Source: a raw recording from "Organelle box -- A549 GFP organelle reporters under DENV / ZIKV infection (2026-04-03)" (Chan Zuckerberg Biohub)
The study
Live A549 human lung adenocarcinoma cells, each well carrying one GFP-tagged organelle marker, were imaged in 3D every 6 h on a spinning-disk confocal in two uninfected wells, one dengue-infected well and one Zika-infected well per marker. The collection allows organelle markers and cell appearance to be compared across conditions.

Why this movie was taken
It is one of 17 uninfected control fields with this marker (wells A6 and B6); this one is from well A6. Left: GFP-tagged MAP1LC3B, a marker for autophagosomes, as a maximum projection that may not span the cells' whole depth, shown reduced in size with gamma 0.7 and fixed contrast; the brightest parts can saturate. Right: label-free phase of the same field, one plane. 0.352 µm per pixel. There are only 4 frames, at 0, 6, 12 and 18 h after the first, so cells can move, divide or detach unseen between frames. No virus was added here; in the infected wells filming began a few hours after virus addition. No correction was made for bleaching, drift or focus. Fields of one well may overlap and are not independent replicates. The field was not chosen for what it shows and may be uneventful.

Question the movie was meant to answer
Without virus, how do the MAP1LC3B signal and the cells' number, shape and arrangement look over 18 h, and do they change?

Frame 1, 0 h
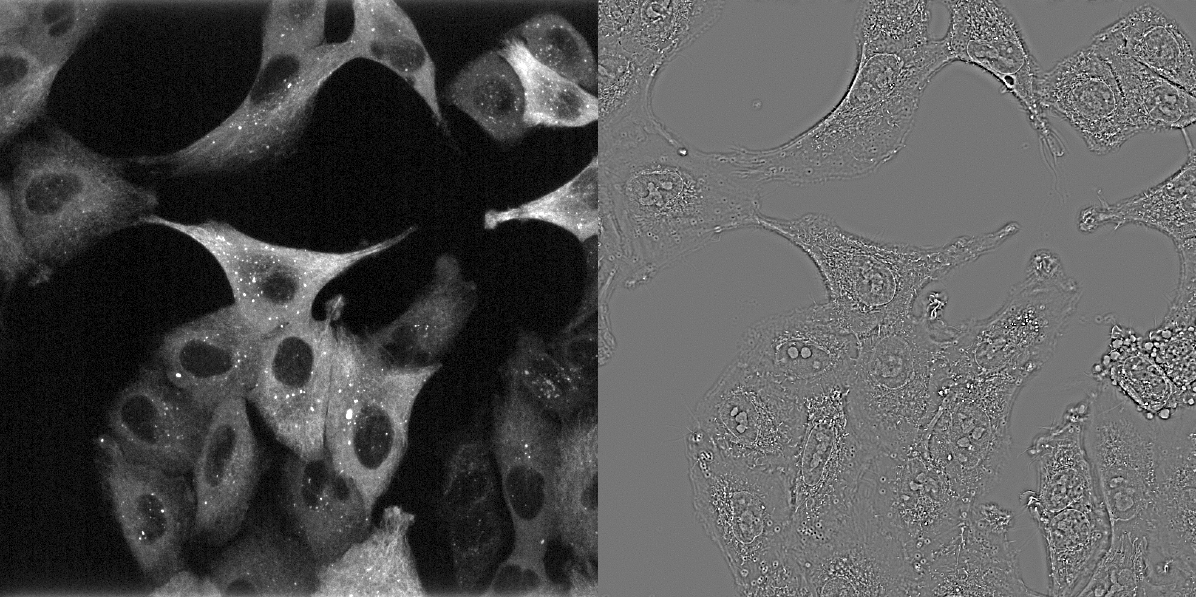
These A549 cells are running basal autophagy, the housekeeping pathway that encloses worn organelles and protein aggregates in autophagosomes and delivers them to lysosomes. MAP1LC3B normally sits free in the cytosol; when autophagy is engaged it is joined to phosphatidylethanolamine on the growing membrane, so GFP-MAP1LC3B shows a diffuse pool plus puncta. Here most cells have that pattern: a cytosolic haze that largely spares the nuclei, and a scatter of small puncta, often near the nucleus. A few larger bright bodies could be clustered autophagosomes, autolysosomes or tagged-protein aggregates. Puncta number alone cannot separate faster formation from slower lysosomal clearance. The faint fibrous texture in some cells may be tagged protein along microtubules, which LC3 is known to bind.

Diffuse signal differs severalfold between neighbours, probably reflecting expression level and cell thickness more than autophagic activity.

The culture is subconfluent, with roughly 30% of the field bare. Cells pack into an epithelial-like island, while cells bordering open substrate stretch long processes, as the triangular cell above the island does, and have room to migrate and divide. Most are flat and well spread with visible nucleoli, but two neighbours at the right margin are covered in blebs in phase. The fully visible one keeps an intact nuclear outline and is dim in GFP-MAP1LC3B, with a tight cluster of puncta. Blebs occur in dying cells but also during spreading and cytokinesis (PMC6391022), so this pair could be stressed, dying or recently divided.

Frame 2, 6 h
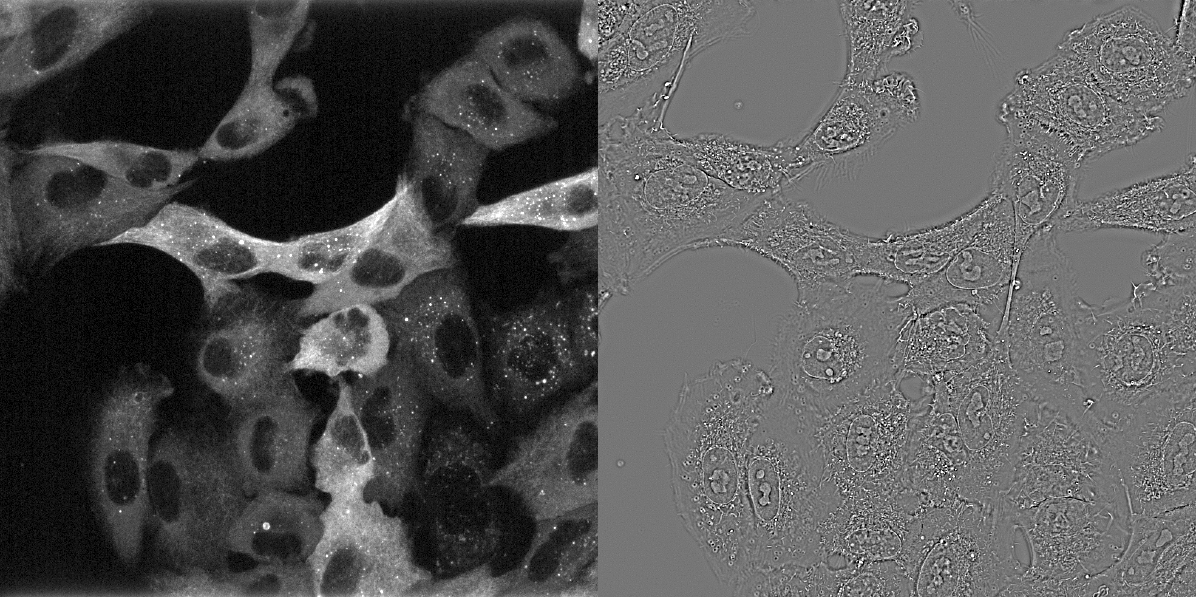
The cells have been crawling and re-forming contacts while basal autophagy carries on; bare substrate has fallen from roughly 30% to just over 20% of the field. A chain of bright cells now spans open substrate between the left-hand cells and the upper-right group. Two of them share the brightness and dense puncta of the earlier triangular cell, so they may be its daughters, though no division was caught. Near the top, one cell has narrowed to a compact body with a ruffled lobe, and fine fibres trailing over bare substrate suggest retracted adhesions.

Within the island, bright cells with scalloped edges now lie among dimmer ones. One has a lobed dark centre in GFP, but phase shows a broader, rounder nuclear outline there, so bright cytoplasm above or below the nucleus probably hides part of it.

Puncta remain small and scattered, with no field-wide rise in their number per cell area, so autophagosome supply and clearance probably stay near balance. Where the two blebbing cells were, two flat, dim, puncta-rich cells now lie side by side. They match that pair in dimness, dense puncta and position, so the blebbing was probably reversible and the cells respread, perhaps after a division; replacement by other cells cannot be excluded.

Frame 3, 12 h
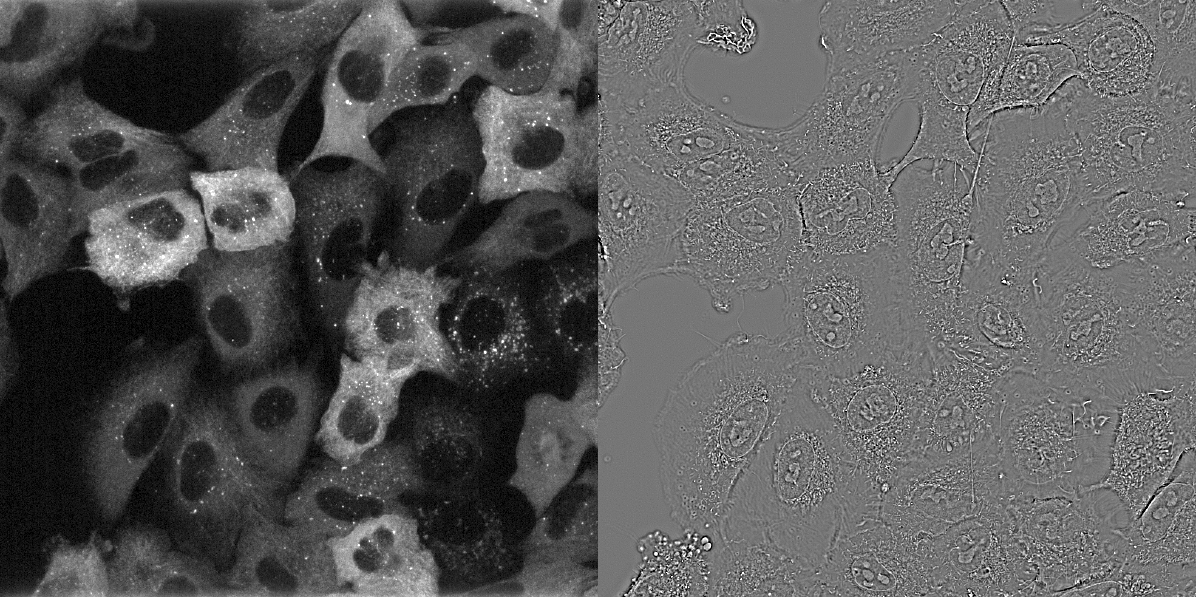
The cells are closing the open substrate and settling into a more continuous sheet, with basal autophagy still running; less than a tenth of the field is now bare. Spreading and migration, probably with some unseen divisions, have filled most of the upper gap; one cell there anchors two corners around a concave free edge, as expected of a contractile cell under tension. The stretched bright chain is gone. Two compact, polygonal cells, one brighter than the other as in the chain's left half, now abut near its former left end and may be the same cells after losing their long attachments, though six hours is too long to be sure.

At the upper-left edge a cell trails a thin, folded lobe into the remaining gap, like the ruffled lobe at 6 h, probably a retracting or ruffling margin. A bright cell at the lower-left edge carries true blebs along its free border. That could be stress, early death, or transient blebbing like that which the right-hand pair seems to have recovered from.

MAP1LC3B puncta remain small and scattered in most cells. A dim cell at right again has dense puncta around its nucleus, as does its neighbour at the margin; they are probably the pair seen at 6 h, suggesting a lasting difference in autophagosome load between cells. Puncta over nuclei probably lie above or below them, merged by the projection.

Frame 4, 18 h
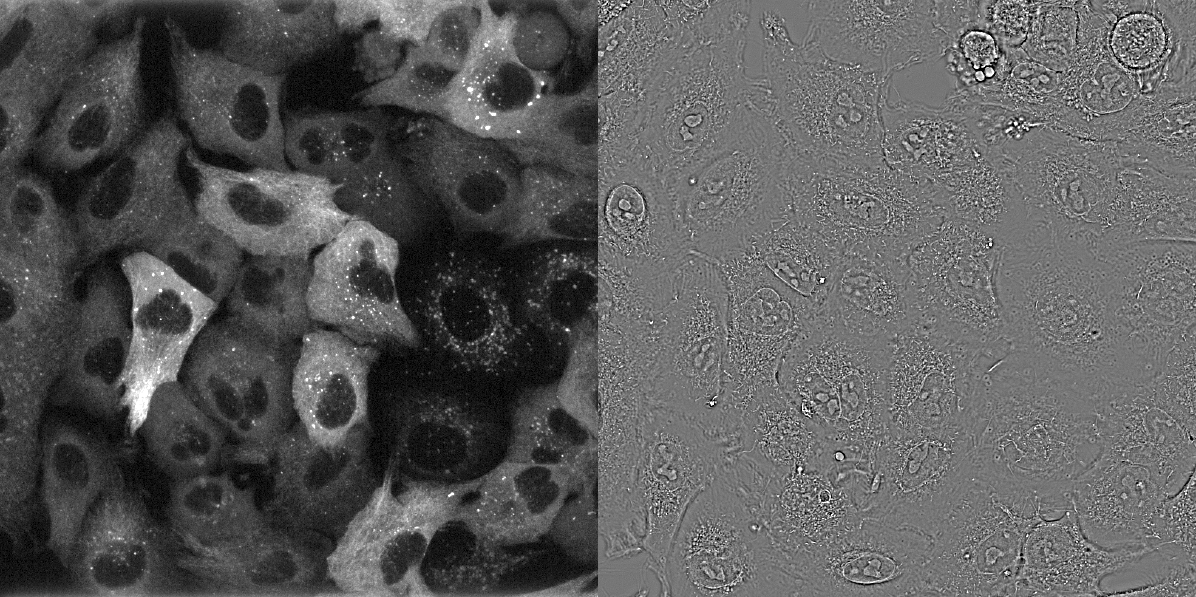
The cells have nearly closed the sheet: spread cells now occupy the open areas at left, leaving narrow clefts and a small gap near the top, with under 2% of the field bare. Migration and spreading, probably with unseen divisions, would explain the crowding, although cells also cross the field's edges. The compact bright pair seems to have separated. One likely member is now a wedge with a narrow bright tail, as in a crawling cell slow to release its rear; the other, which keeps its lower brightness, may be the elongated cell above. The two scalloped cells probably persist with smoother borders.

Rounded cells cluster at upper right. The one with attached blebs may be dying, though blebs alone do not prove it. The large smooth one, about 21 µm across, is probably in mitosis: GFP-MAP1LC3B fills it without the usual nuclear shadow and phase shows no nuclear outline, as after nuclear-envelope breakdown, though detachment is not excluded. The blebbing at the lower-left edge is no longer seen.

MAP1LC3B shows no field-wide rise; puncta per cell area and mean signal are, if anything, slightly lower, which bleaching or focus could explain. The two dim, puncta-rich cells at right seem to persist, supporting a lasting cell-to-cell difference, whereas an upper-right cell carries unusually large bright bodies, perhaps autolysosomes or aggregates. Over 18 h, arrangement changes far more than basal autophagy appears to.

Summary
These A549 cells run basal autophagy while building an epithelial-like sheet. MAP1LC3B is lipidated onto growing autophagosome membranes, which later fuse with lysosomes, so the reporter shows a cytosolic pool plus puncta. At 0 h, the cells formed an island and stretched groups separated by bare substrate, about 30% of the field. By 6 h, a chain of bright cells bridged that gap. By 12 h, more cells had spread into the upper gap and the chain was gone, with two compact bright cells near its former left end. By 18 h, the sheet was nearly closed, with under 2% bare. Migration and spreading, probably with unseen divisions, drove this, though cells entering the field could contribute; drift was only about 5–7 µm per interval up to 12 h. Two blebbing cells at 0 h probably respread by 6 h, so blebbing at 12 and 18 h need not mean death; a smooth round cell at 18 h is probably mitotic. Most cells kept small, scattered puncta throughout, so autophagosome formation and clearance probably stayed roughly balanced, although puncta alone cannot measure flux.

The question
Partly answered. Without virus, MAP1LC3B stayed a diffuse cytosolic signal with small puncta in all four frames, with brightness and puncta load varying strongly between cells. Puncta per cell area did not rise (about 10 per 1000 µm² at 0 to 12 h, 8 at 18 h), and mean signal in cells fell about 10%; mean signal also fell in two other control fields, so bleaching or focus could explain it. The same count rose by about 70% in a dengue field, so a change of that size would have shown. Cell number rose from about 30 at 0 h to about 40 at 18 h, counted by eye with edge-cut cells included. Long, stretched shapes at 0 and 6 h gave way to more compact, polygonal cells at 12 and 18 h. Four frames cannot separate division from migration, and uncorrected bleaching or focus and incomplete projection could hide modest MAP1LC3B changes. One field cannot represent all controls.

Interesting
1. Two dim, puncta-rich neighbours at right seem to persist from 0 to 18 h, beginning as the blebbing pair. They may be sisters from a recent division with low reporter expression, or hold more LC3 on membranes. Persistence is likely; its cause is uncertain. Track every 10 min, then compare a lipidation-deficient G120A reporter and puncta with and without bafilomycin.

2. Lobed or divided nuclear shadows in GFP seem commoner at 12 and 18 h, including in bright cells. Some may be multinucleation or nuclei deformed by crowding, but phase shows a rounder nucleus in at least one, so overlying cytoplasm in the projection can mimic lobes. Another control field from this well already has many at 0 h, which argues against slowly accumulating light stress as the sole cause. Confidence is low. Test with DNA and lamin staining at matched densities.

3. The upper-right cell with large bright bodies at 18 h lies near rounded and blebbing cells. It might be taking up debris by LC3-associated phagocytosis, but autolysosomes or aggregates are equally plausible. Confidence is low. Test with labelled dying cells, LAMP1 and p62 staining, and ATG16L1 K490A cells, which lose LC3 lipidation onto single membranes but keep canonical autophagy (PMC5813257).

